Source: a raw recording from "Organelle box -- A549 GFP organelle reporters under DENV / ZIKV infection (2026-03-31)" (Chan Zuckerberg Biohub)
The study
Live A549 human lung adenocarcinoma cells, each well carrying one GFP-tagged organelle marker, were imaged in 3D every 6 h under four conditions: two uninfected replicate wells, a Dengue-infected well and a Zika-infected well.

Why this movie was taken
It is one field of many in a systematic collection, not chosen for what it shows and possibly uneventful. It comes from Zika well D6 (9 fields with this marker); comparison wells are C6 (Dengue) and A6, B6 (uninfected). Left panel: GFP-RAB11A, a recycling endosome marker, as a maximum projection that may not span the full cell depth; gamma 0.7, fixed contrast, and the brightest parts can saturate. Right panel: label-free phase of the same field, one plane. Spinning-disk confocal, 0.352 µm per pixel. Only 4 frames, 0, 6, 12 and 18 h after the first; filming began a few hours after virus was added (exact delay and dose not given). No channel reports which cells are infected. Cells can move, divide or detach unseen between frames. Bleaching, drift and focus are uncorrected. Fields of one well may overlap and are not independent replicates.

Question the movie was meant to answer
Do the RAB11A signal, cell shape or cell number change over 18 h in a Zika-exposed well, and would any change differ from uninfected or Dengue wells?

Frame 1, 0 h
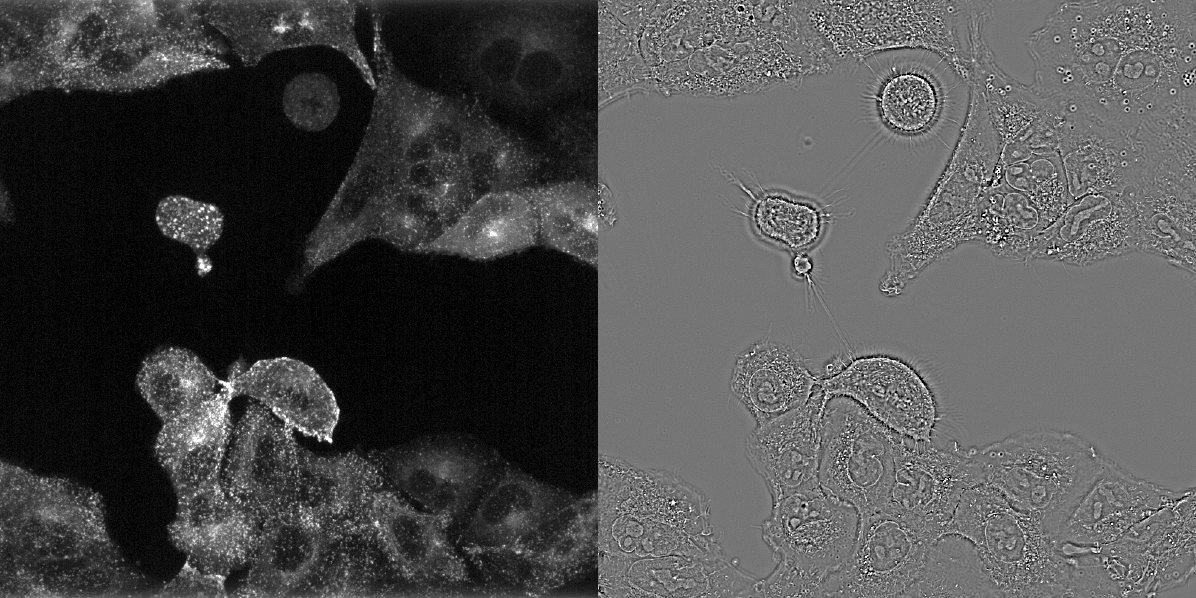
These A549 epithelial cells keep returning internalised membrane and receptors to their surface, and RAB11A is the GTPase that marks the recycling endosomes doing this work. In its GTP-bound form it recruits effectors such as FIP proteins and myosin V, which help carry vesicles between a compartment near the centrosome and the plasma membrane. Zika virus replicates on ER membranes and leaves through the secretory pathway. RAB11 has been linked to flavivirus release in other work, so infection might redistribute this marker or eventually round and kill cells.

At this first time point most cells look healthy: they lie spread in islands around open substrate, with clear nuclei and nucleoli in phase. RAB11A fills their cytoplasm as scattered puncta, spares the nuclei, and gathers beside the nucleus in several cells, as expected of a recycling compartment. Its level varies between neighbours, probably through uneven expression. A crescent-shaped cell at the island edge carries RAB11A along its margin and at a narrow contact with its neighbours, suggesting endosomes near the cortex, although a thick or folded edge would also brighten in projection.

Two isolated cells are rounded and hold on by retraction fibres. One has coarse, bright puncta and a small attached lobe; the other has dim, diffuse signal and could be mitotic or detaching. Neither shape identifies infection.

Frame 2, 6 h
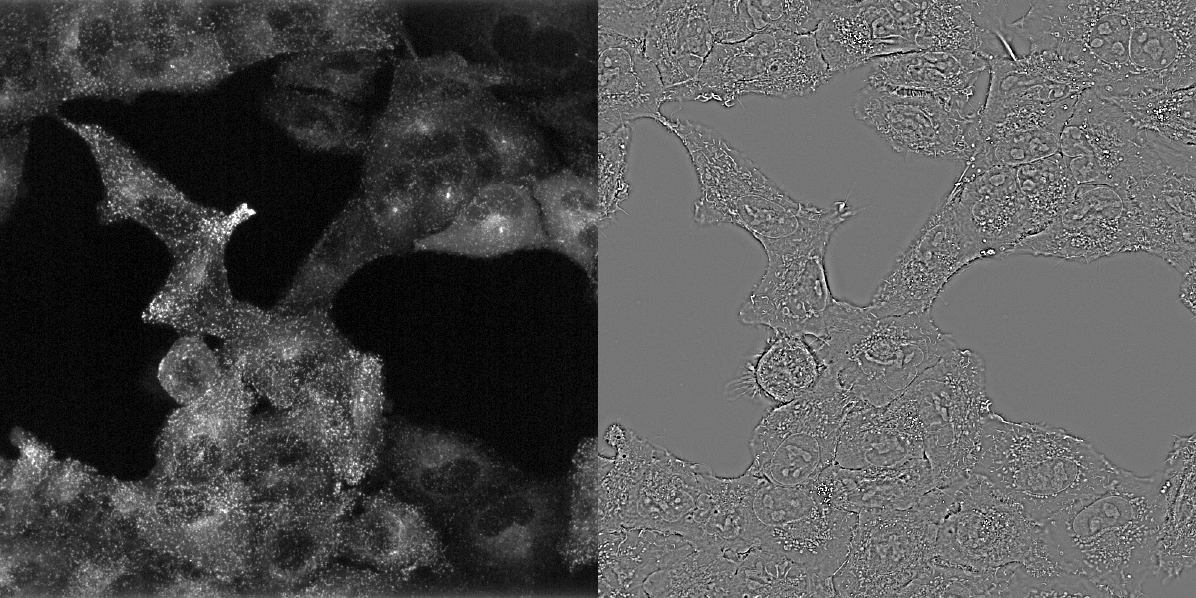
The cells are behaving like a healthy, motile epithelium: they spread, move and close the open substrate, with no clear Zika damage. The dim rounded cell was probably in mitosis, because two adjacent spread cells with similarly dim RAB11A now lie near its position, though the division itself was not seen. The rounded cell with coarse puncta is gone as such. Elongated cells now bridge the gap between islands, and it may have respread into one of them or joined another cell unseen.

In these bridging cells RAB11A puncta crowd into a narrow protrusion and a pointed corner. Recycling endosomes deliver integrins and membrane to moving edges in other cells, so this may reflect local trafficking, but a retracting or thick tip would also look bright. Several cells in the right-hand island keep a compact RAB11A focus beside the nucleus, probably the pericentrosomal recycling compartment. Another cell has rounded up on retraction fibres, perhaps entering mitosis.

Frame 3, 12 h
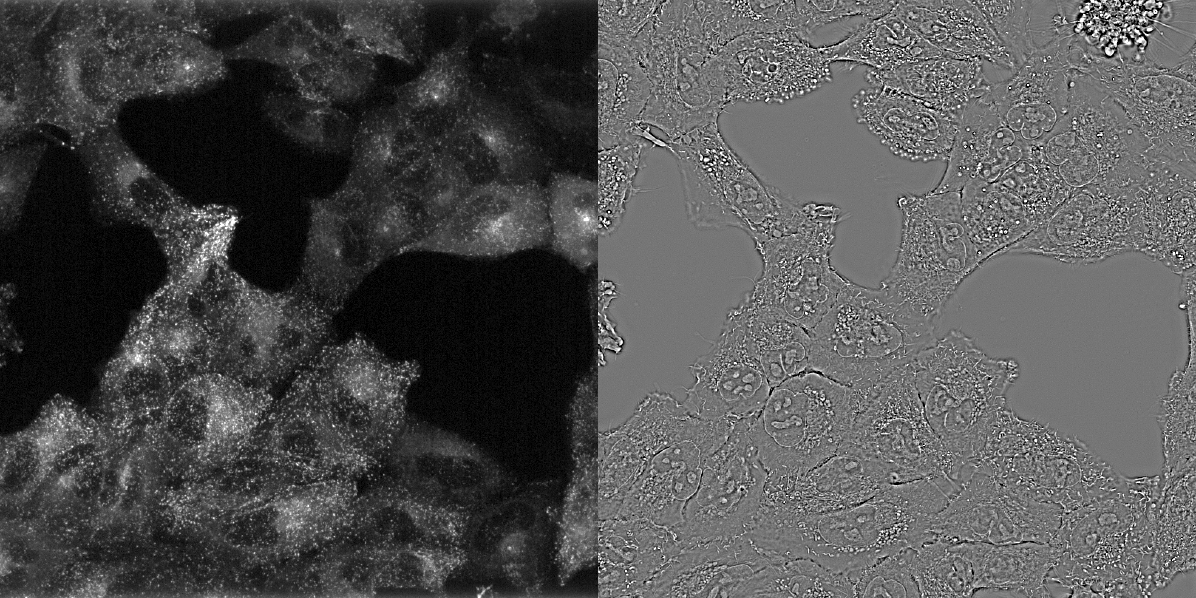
The epithelium is still mostly motile and spread, but one cell has probably died: in the upper right island, phase shows a compact cluster of blebs typical of apoptosis, in which RAB11A is diffuse rather than punctate. It probably died in place. A dim cell with two abutting nuclei lay close to this spot at 0 and 6 h and can no longer be found, and straight retraction fibres radiate from the cluster across newly bared substrate. Some A549 cells die without infection, so the death cannot be assigned to Zika. The lower of the two dim cells, probably a daughter of the rounded cell seen at 0 h, now carries a row of small beads along its free edge but keeps a clear nucleus.

The rounded cell at the lower island's edge is gone and two adjacent spread cells lie near its place, consistent with mitosis, though it may simply have respread. The bridge has merged more broadly with that island. Its upper cell is dimmer with a thin lamella: it may have flattened, which dims a projection, or another cell may have replaced it. Puncta still crowd at the narrow protrusion, suggesting a lasting tip or a thick edge rather than a brief burst of delivery.

In several lower-island cells RAB11A now forms broad patches beside the nucleus, clearest in one large cell. Recycling endosomes may be gathering near the centrosome, although thicker cytoplasm there would look similar, and scattered puncta remain.

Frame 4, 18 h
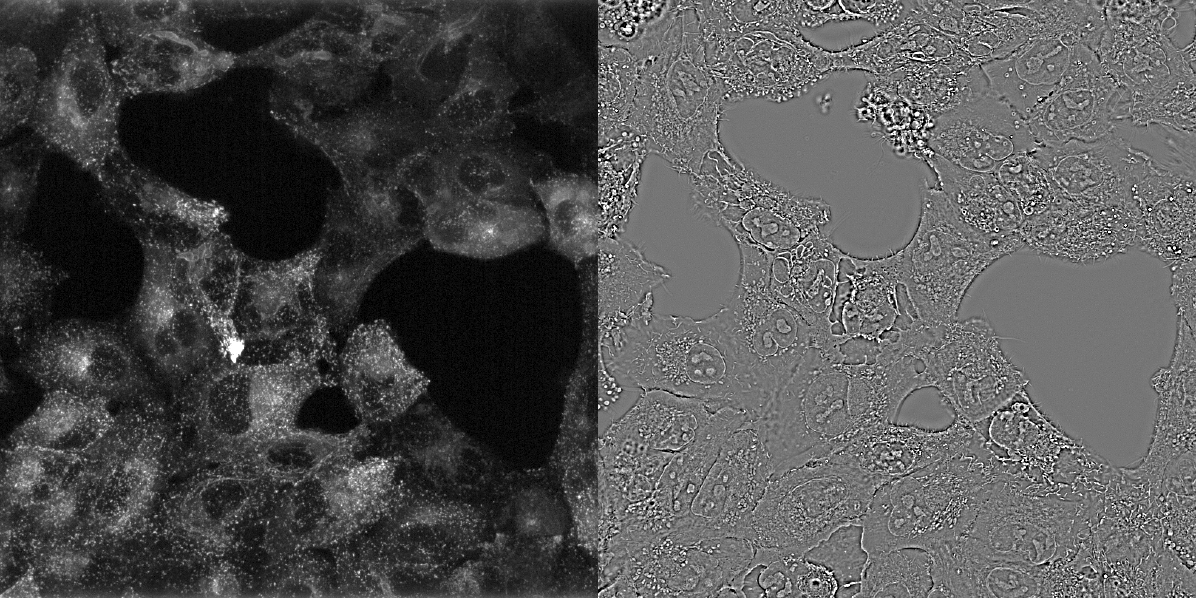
The epithelium remains mostly spread and is still covering substrate, but more of its cells now look damaged. A blebbed cluster occupies the place of the lower dim cell, whose edge was beaded at 12 h. That cell can no longer be found while its dim partner remains, so it probably died there rather than the earlier corpse drifting in. A second cluster appears at the upper left edge, and the 12 h corpse is largely gone, with neighbours covering its site. Two contracted cells have coarse phase borders, and a cell beside one of them has several rounded clear outlines next to its nucleus, traced in part by RAB11A; these could be vacuoles or folded membrane. Coarse, high-contrast phase texture rose from about 580 to 1,480 µm² since 12 h. Stress or death fits this rise, but infection is unmarked.

Contacts have also been rearranged: a cell has spread into the left gap, while a small opening separates cells within the lower island. Where the islands join, RAB11A endosomes crowd down a tapered process to a saturated tip beside a contracted cell. This may be a trailing tail gathering recycling membrane as it retracts, though a thick fold or a dying fragment would look similar. The older narrow edge is still punctate, so the tip is probably a separate structure.

Juxtanuclear RAB11A patches persist, and fine lines curve around some nuclei, possibly tubular endosomes or membrane folds. No RAB11A change is shared across the cells.

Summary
RAB11A directs recycling endosomes that return internalised membrane and receptors to the cell surface, drawing on scattered vesicles and a compartment near the centrosome. These A549 cells kept that organisation while moving and filling open substrate, with more damaged-looking cells by the end.

At 0 h, spread islands carried RAB11A puncta, with juxtanuclear foci in some cells; two isolated cells were rounded. By 6 h, two adjacent dim cells lay near the dim rounded cell's former place, suggesting an unseen division, and elongated cells bridged the islands with puncta crowded at a narrow protrusion. By 12 h the bridge had broadened, broad juxtanuclear patches were clearer in the lower island, and a cell with paired nuclei had probably died where it lay. By 18 h one of the two dim cells had probably died in place, another blebbed cluster lay at the field edge, two cells had contracted, a small opening had appeared in the lower island, and RAB11A filled a saturated tip between neighbours. Most cells remained spread, with intact-looking nuclei.

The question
The movie answers this partly for change over time; comparison fields give a hint, not proof, about Zika. Cell cover rose throughout, from about 61% to 84% of the field. Three uninfected fields gained a similar or larger share (54 to 80%, 57 to 90%, 74 to 97%), so spreading was not clearly blocked; cover is not a cell count.

Cell shape is where the wells may differ. Coarse or blebbed phase texture reached about 1,480 µm² here and 1,020 µm² in a second field of the Zika well at 18 h, against 100 to 260 µm² in the uninfected fields and 440 µm² in one Dengue field. Blebbed cells also occurred in the Dengue field, and two fields of one well are not replicates. In other work, A549 cells infected with an epidemic Zika strain showed no detectable apoptosis at 24 h (PMC6912272), so early death need not be viral.

RAB11A showed no shared redistribution. The share of cell area in bright RAB11A patches stayed at 7 to 8% here and 6 to 8% in uninfected fields. Mean signal over cells fell about 13% here and 6% in the second Zika field, while the uninfected fields rose 5 to 13% and the Dengue field 4%; thickness, projection, focus and bleaching prevent reading this as a change in RAB11A level. More wells and infection staining are needed.

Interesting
1. Damaged-looking cells increased between 12 and 18 h in both Zika fields examined. Here one probable product of a division at the start seems to have died while its partner remained. Confidence is moderate for the deaths, low for a viral cause. A death dye, viral antigen staining and replicate wells would test it.

2. RAB11A crowds at narrow cell ends: a protrusion at 6 and 12 h, then a saturated tapered tip at 18 h. A549 motility depends on the RAB11 effector RCP, which also promotes N-cadherin recycling (PMC5739595), so membrane may be delivered to or collected in these processes. Confidence is low, because a fold or dying fragment would also brighten. Minute-scale 3D imaging with membrane and cadherin labels would test it.

3. Juxtanuclear patches became broader in some lower-island cells at 12 and 18 h. Zika replication vesicles gather on one side of the nucleus near the centrosome in A549 cells (PMC13288479), so infection might displace or draw in this compartment, but uninfected cells also have such patches. Confidence is moderate for the patches, low for the cause. Co-staining centrosomes and viral RNA, with volume-normalised RAB11A, would separate crowding from infection.

